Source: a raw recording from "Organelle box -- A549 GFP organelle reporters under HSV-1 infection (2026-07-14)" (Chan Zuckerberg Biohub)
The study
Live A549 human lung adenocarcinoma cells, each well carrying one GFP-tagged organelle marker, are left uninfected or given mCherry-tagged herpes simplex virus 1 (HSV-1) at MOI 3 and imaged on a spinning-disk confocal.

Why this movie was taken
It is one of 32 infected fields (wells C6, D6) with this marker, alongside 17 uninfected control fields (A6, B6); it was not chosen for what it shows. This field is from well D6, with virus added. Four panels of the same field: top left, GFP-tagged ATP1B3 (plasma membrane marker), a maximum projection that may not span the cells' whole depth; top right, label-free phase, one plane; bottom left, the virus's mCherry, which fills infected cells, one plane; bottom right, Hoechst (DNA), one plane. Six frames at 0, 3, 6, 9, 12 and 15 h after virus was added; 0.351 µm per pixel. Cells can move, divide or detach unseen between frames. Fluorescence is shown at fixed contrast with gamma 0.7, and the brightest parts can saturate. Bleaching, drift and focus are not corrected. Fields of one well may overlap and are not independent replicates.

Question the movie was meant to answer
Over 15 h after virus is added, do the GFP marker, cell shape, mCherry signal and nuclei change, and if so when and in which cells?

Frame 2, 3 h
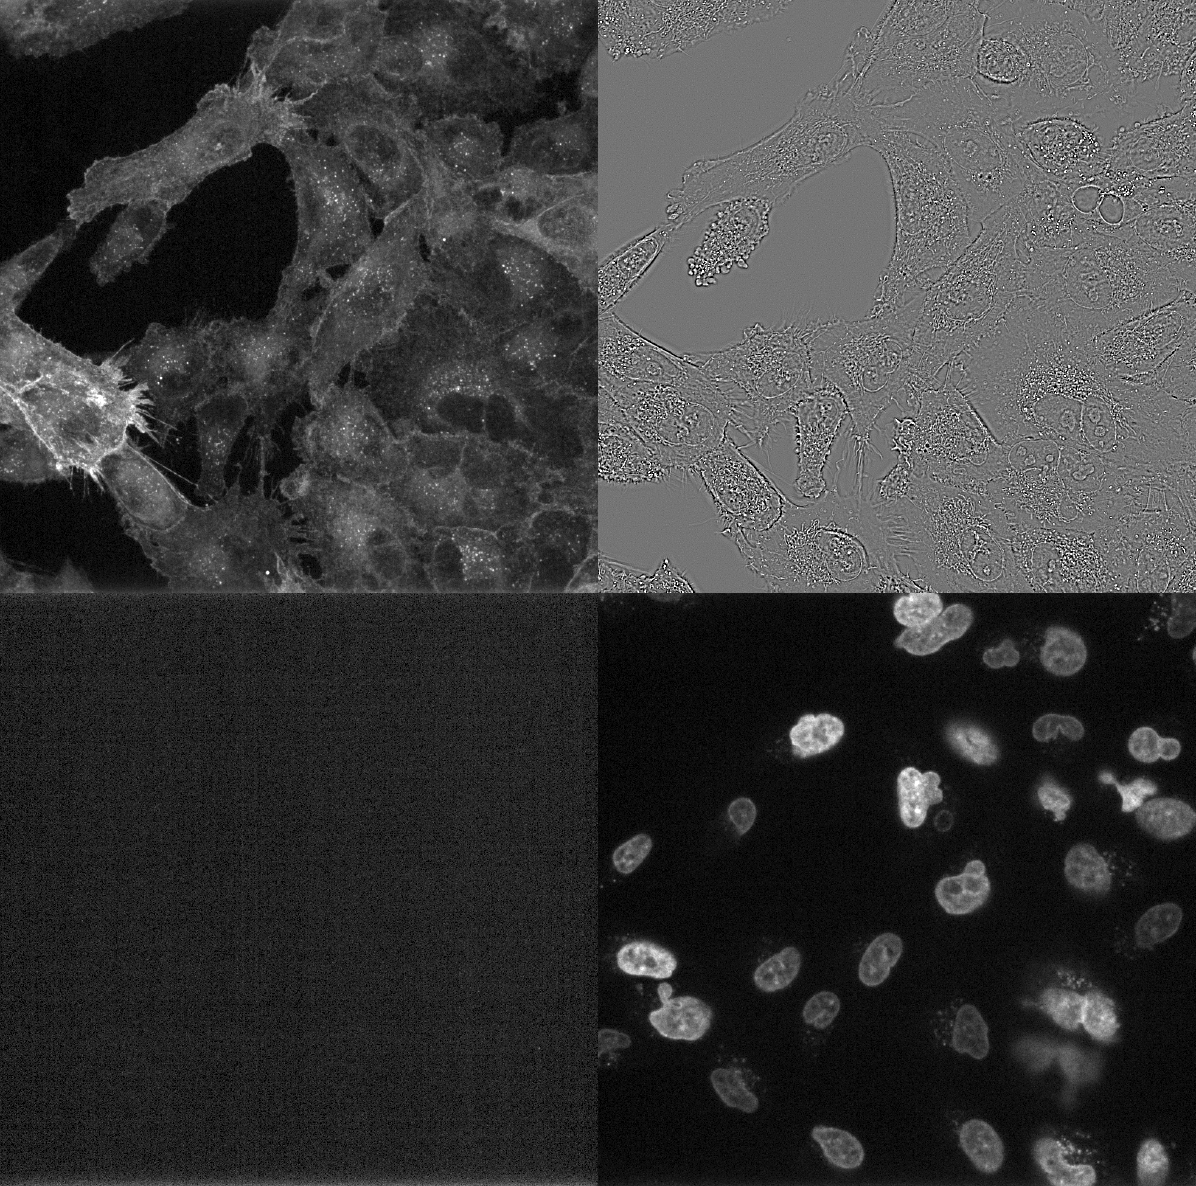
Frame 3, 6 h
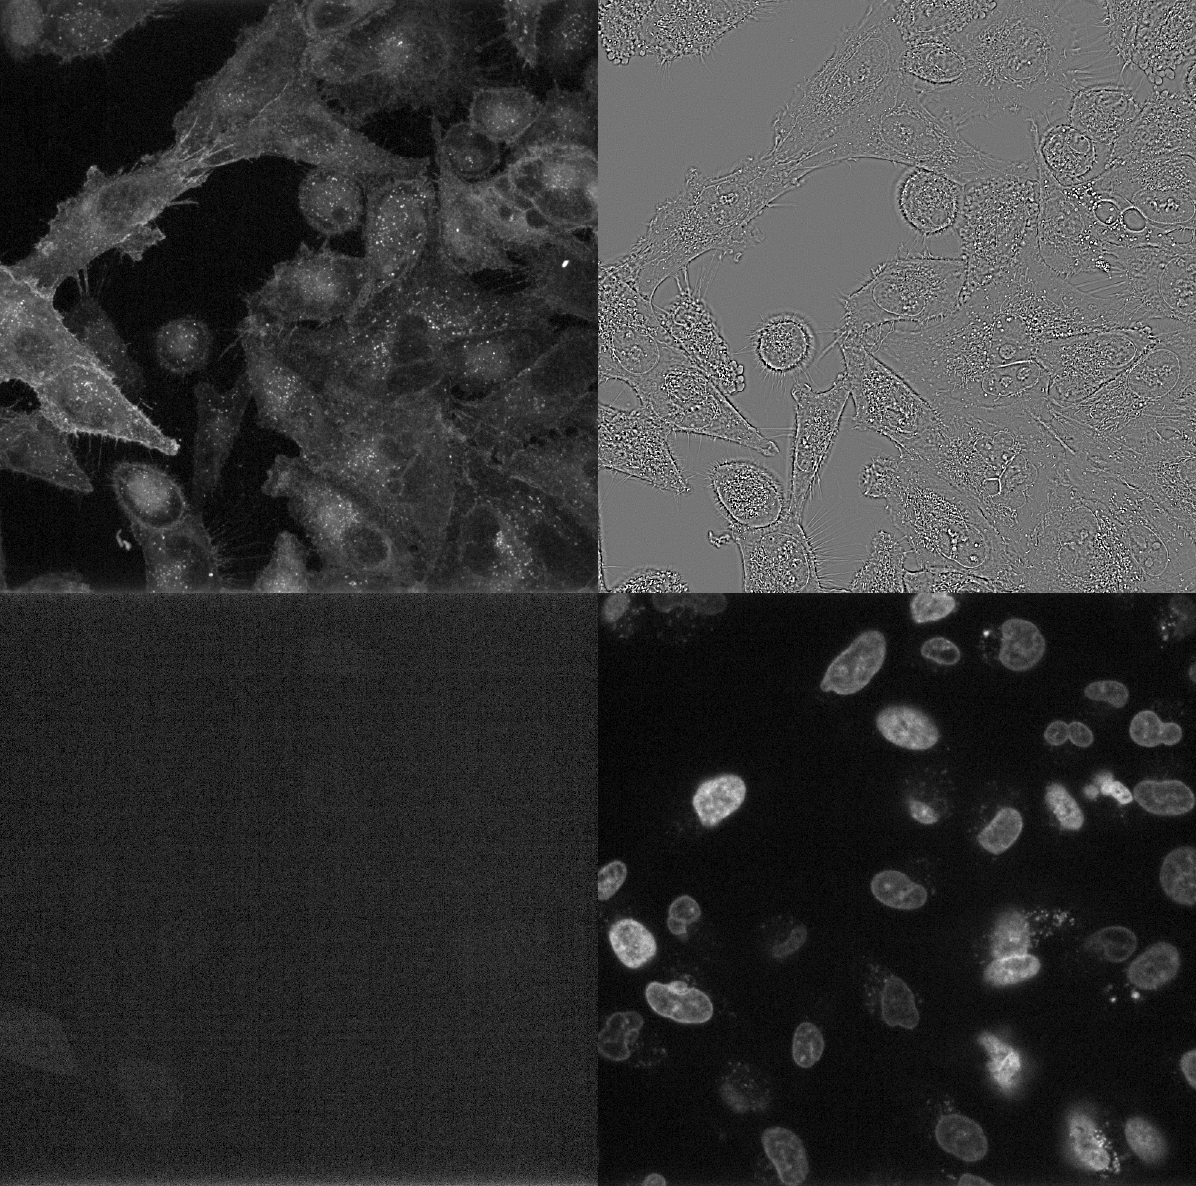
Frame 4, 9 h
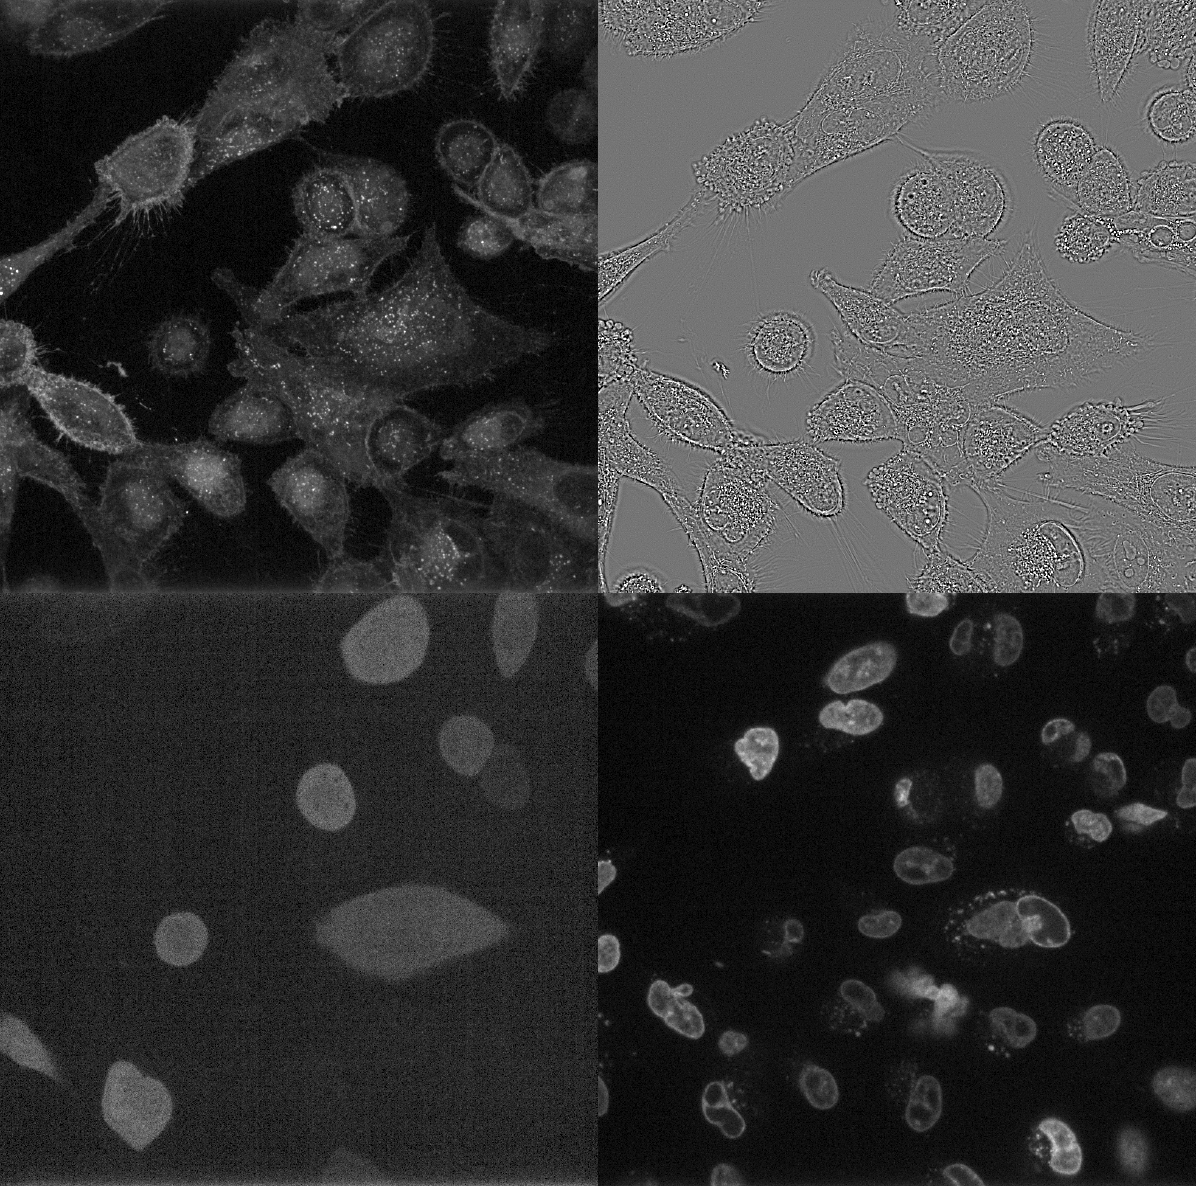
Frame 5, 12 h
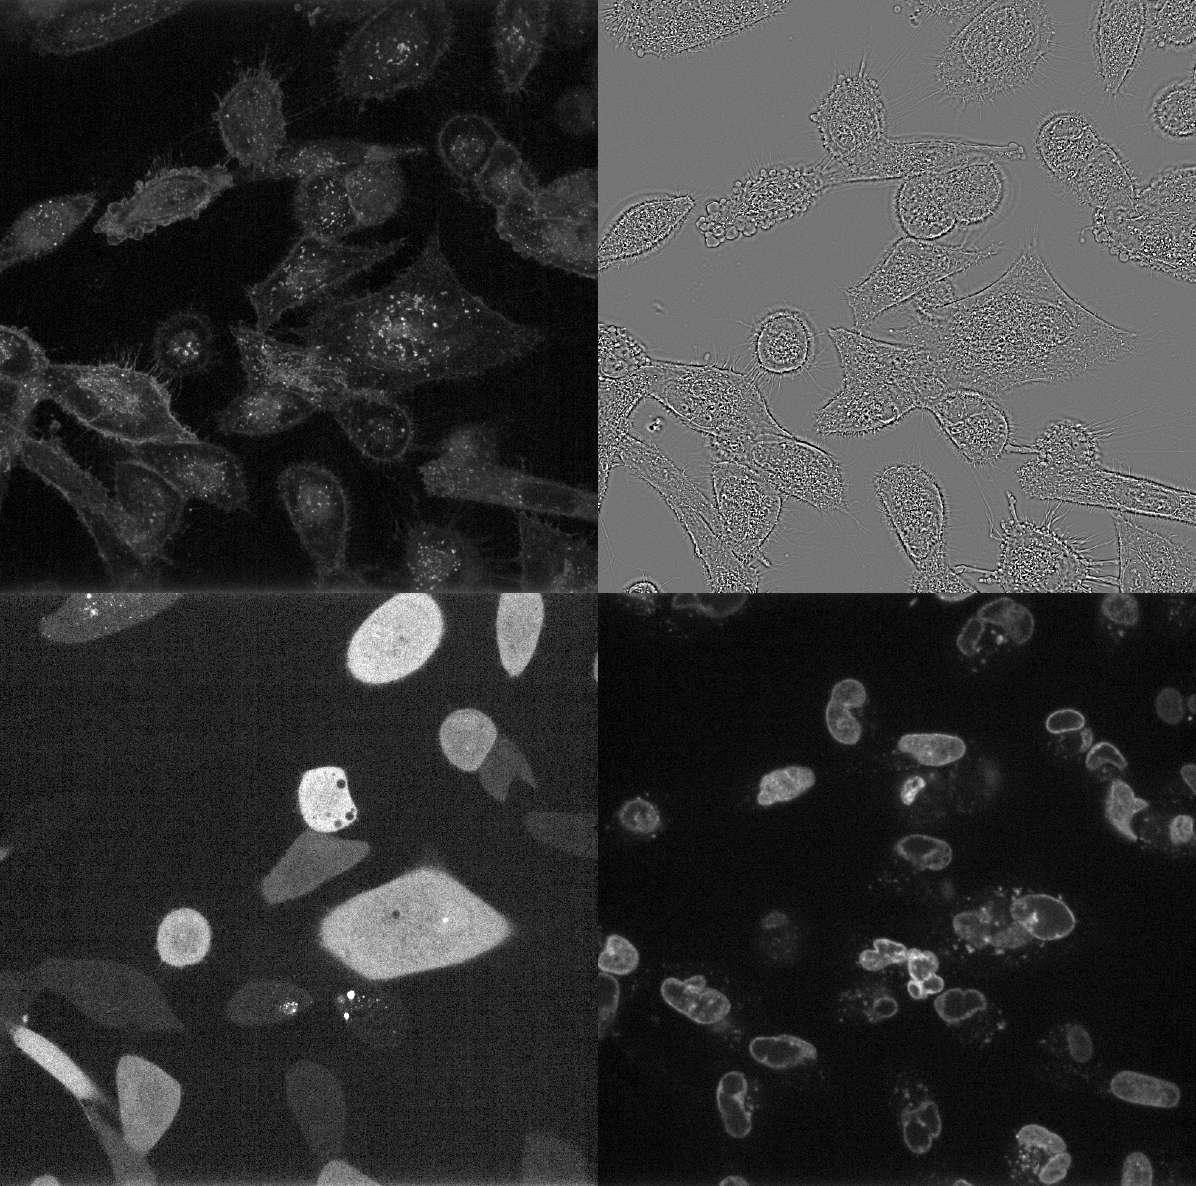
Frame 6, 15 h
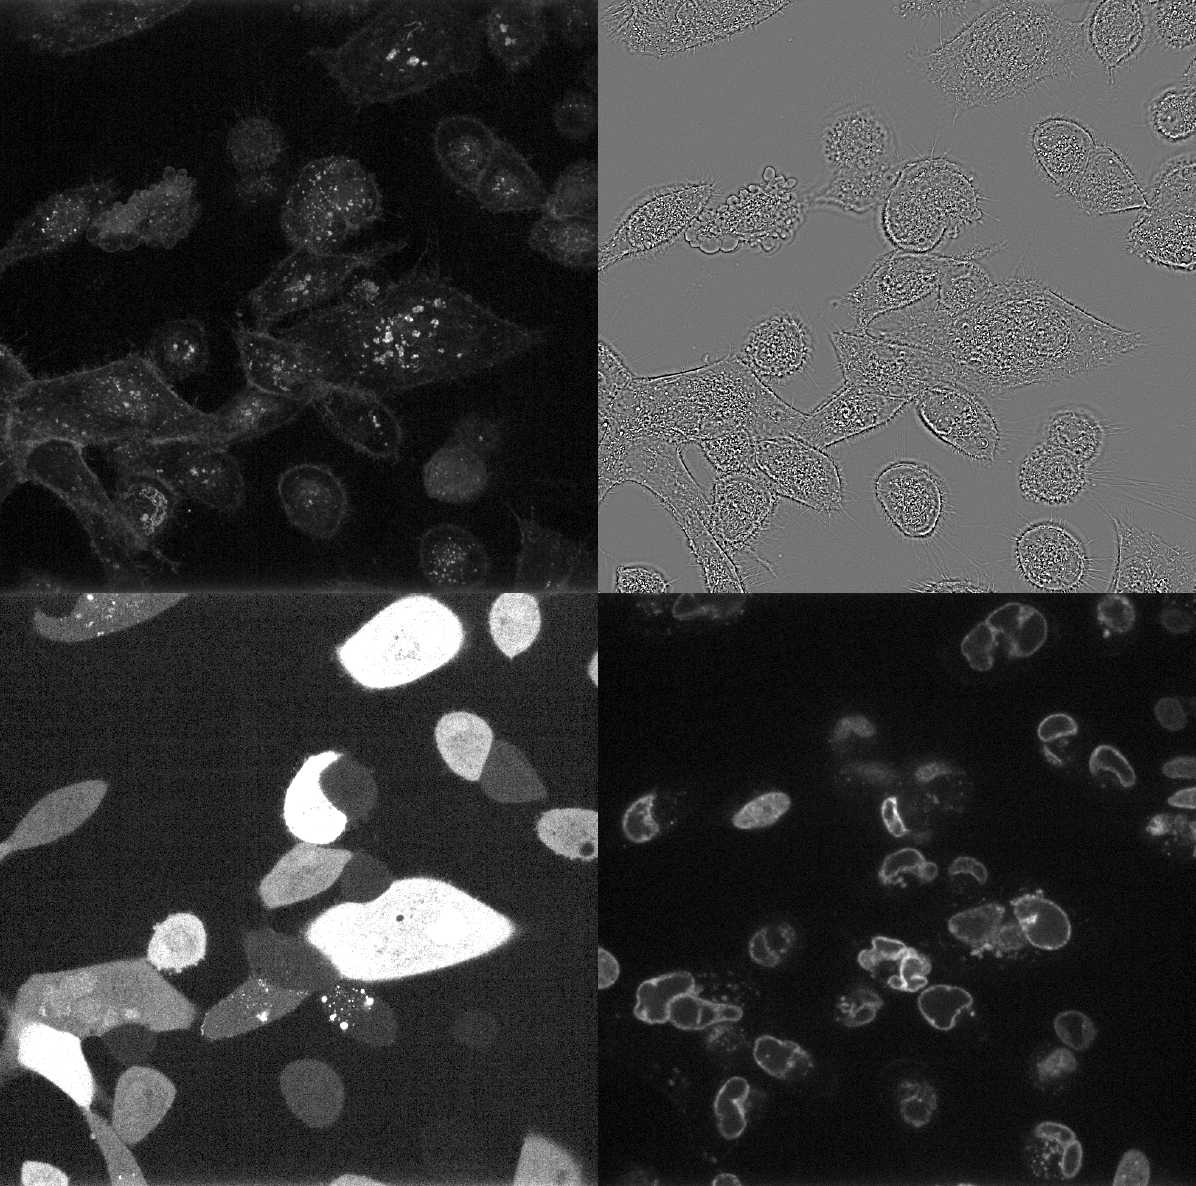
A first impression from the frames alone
Remaining ATP1B3 puncta become fewer, larger and partly ring-like. Seen: many small puncta at 9 h become coarser at 12 h and fewer, larger bodies at 15 h, some ring-like and near 3 µm, while this cell's edges fade. Known: HSV-1 reorganises Golgi and endosomal membranes during envelopment. Inference: the pump subunit may be internalised into, or trapped in, swelling endosomes, multivesicular bodies or fragmented Golgi, and these may include membranes used by the virus. Clustering of unfused carriers would look similar at this resolution.

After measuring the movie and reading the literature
Sodium-pump marker dots clump in infected cells
In a followed herpes-infected cell, and at higher density in reporter-bright areas of 4 of 4 infected fields, the small internal dots of a tagged sodium-pump subunit (ATP1B3) gave way by 15 h to fewer, lumpy bodies about 2–4 µm across, which were no denser in reporter-dark areas than in uninfected fields.

Limits first. Only one cell was measured through time, the fraction of bright cells with bodies was not counted, and no marker identifies the organelle. The counts cover 4 infected and 2 uninfected fields.

ATP1B3 is a beta subunit of the sodium pump. In uninfected A549 cells the tagged protein marks the surface and many small internal dots to the end of both control films. In the infected field one large spread cell keeps its place from 9 to 15 h while its dots go from 160 to 106 to 71 and the share of spot signal in objects above 1 µm² goes from 48 to 88%. Total GFP in that cell falls by 32% as spot signal rises by 44–59%.

The bodies go with the virus reporter. At 15 h 38 of 51 lie in bright areas: 1.43 per 1000 µm², against 0.41 in intermediate and 0.15 in dark areas; uninfected fields give 0.12. Half of the 38 are in the main field; the other three still give about 1.0, with only 3 bodies in one of them. Total counts rise clearly by 15 h in the main field and C_6_0, not in the other two. Planted bodies were recovered at 0.80–0.84 in controls and 0.96–1.0 in infected fields; a looser cut loses the difference in raw counts, and a stricter one exaggerates it.

Could the imaging make this? GFP is a maximum projection, so dots at different depths can overlap into one body, and signal outside the stack is lost. That may add to lumpy bodies and to the dimming. It does not easily explain a cell that stays spread and keeps sharp small dots beside the bodies. Three-hour steps hide whether dots fuse.

The first report's ring shape fails: 2 of 19 bodies have a slightly dim centre; most look like packed dots. Swelling is not shown.

Inference: clustered post-Golgi or endolysosomal carriers. Several infected cells show a filamentous pattern at 9–12 h, not counted. Bodies often sit on Hoechst-channel spots, 33 of 41, but one field shows no correlation at 15 h, and nearness to nuclei and autofluorescence remain. Internalisation, viral use and cause are untested; late toxicity is not excluded.

The nearest paper opened, PMC7948757, reports endosome gathering and Golgi fragmentation in staged HSV-1 infection. Tomography (PMC9262197) found narrower juxtanuclear vesicles, favouring clustering. What is left as new is the cargo and the followed change from dots to bodies; no report of it was found in a limited open-access search. The record has no paper.

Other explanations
1. Dots packed together without fusing (about 55% as the physical form; compatible with the best explanation). For: lumpy bodies, no consistent ring; tomography reports narrower, more concentrated vesicles. Against: nothing decisive at 0.35 µm pixels.
2. Fragmented or condensed Golgi/TGN holding pump (about 25%). For: PMC7948757 reports late Golgi fragmentation. Against: scattered dots already at 0 h and in controls.
3. Degradative end-point (lysosome/MVB) rather than envelopment membranes (about 40%). For: Hoechst-channel overlap in most fields, falling total GFP. Against: no overlap in C_6_8 at 15 h; spot GFP rises.
4. Rounding, retraction or projection stacking dots on one another (about 20% as a major part). For: cells retract, and GFP is a maximum projection. Against: the large cell stays spread 9–15 h and keeps sharp small dots beside the bodies.
5. Detection bias from fading background (about 10%). For: real at the strict cut, with recovery 24–40% in controls. Against: final cut recovers 0.80–0.84 in controls versus 0.96–1.0. Recovery by mCherry class was not measured.
6. mCherry bleed-through (<3%). Against: body–mCherry r -0.04 to -0.10.
7. General late toxicity rather than a specific viral act (about 30%). Not testable here.

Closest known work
Nearest: PMC7948757 (opened, passages): HSV-1 dual reporter in human fibroblasts; early endosomes gather near the nucleus at stages 2–3, the Golgi compacts and then fragments at stage 4. Same: stage-linked endosome/Golgi remodelling. Left as new here: the cargo (ATP1B3), A549 cells, and followed dots giving way to micrometre bodies.
PMC8262985 (opened, passages): recycling endosomes used by HSV-1; CHMP4C depletion gives transferrin-receptor tubules and less at the surface. Differs: needs depletion; fixed cells.
PMC6206470 (opened, passages): BoHV-1 capsids wrapped by HRP-labelled endocytic tubules, citing earlier HSV-1 work. Differs: electron microscopy, no pump.
PMC7539533 (opened, passages): HSV-1 surface proteomics at 6 h, pUL56-dependent losses; no ATP1B hit in text, tables not seen.
PMC13644772 (opened, passages): pUL56 removes voltage-gated channels in neurons. Differs: cargo and cell type; no ATP1 hit in passages.
PMC9262197 (opened, passages): juxtanuclear vesicles more concentrated but narrower; disagrees with swelling of single vesicles.
PMC5676043 (opened, passages): 400 tagged proteins imaged in HSV-1; no ATP1B hit in text.
PMC6121263, PMC11360054 (not opened): pump inhibitors and viruses.
PMC12716837, PMC4379555 (not opened): HSV-1 assembly and glycoprotein localisation.

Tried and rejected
Measurements against or weaker than the reading. A check returned nothing (probably timed out). Whole-field half-maximum areas showed no clear infected–control difference; diffuse edges and folds dominated that measure. Multi-scale blobs: large 8.1% at mCherry >250 versus 2.5% in dark areas at 15 h and 1.5–1.9% in controls at the last frame, but 3–7% at early frames of all wells, including controls. Strict surround cut: 1.32 versus 0.03, inflated because it found 24–40% of bodies planted in controls, so dropped. At a looser 0.7 cut, controls give 5–24 hits per frame and infected 15 h fields 5–22, so the difference in raw counts vanishes; those added hits were not inspected. Ring test: 2 of 19. mCherry overlap: none. Hoechst overlap absent in C_6_8 at 15 h. Total counts do not clearly rise in C_6_8 or D_6_6. Not run: per-cell fraction, tubule counts, recovery by mCherry class. Areas near 0.7–1 µm² are at the sampling limit.

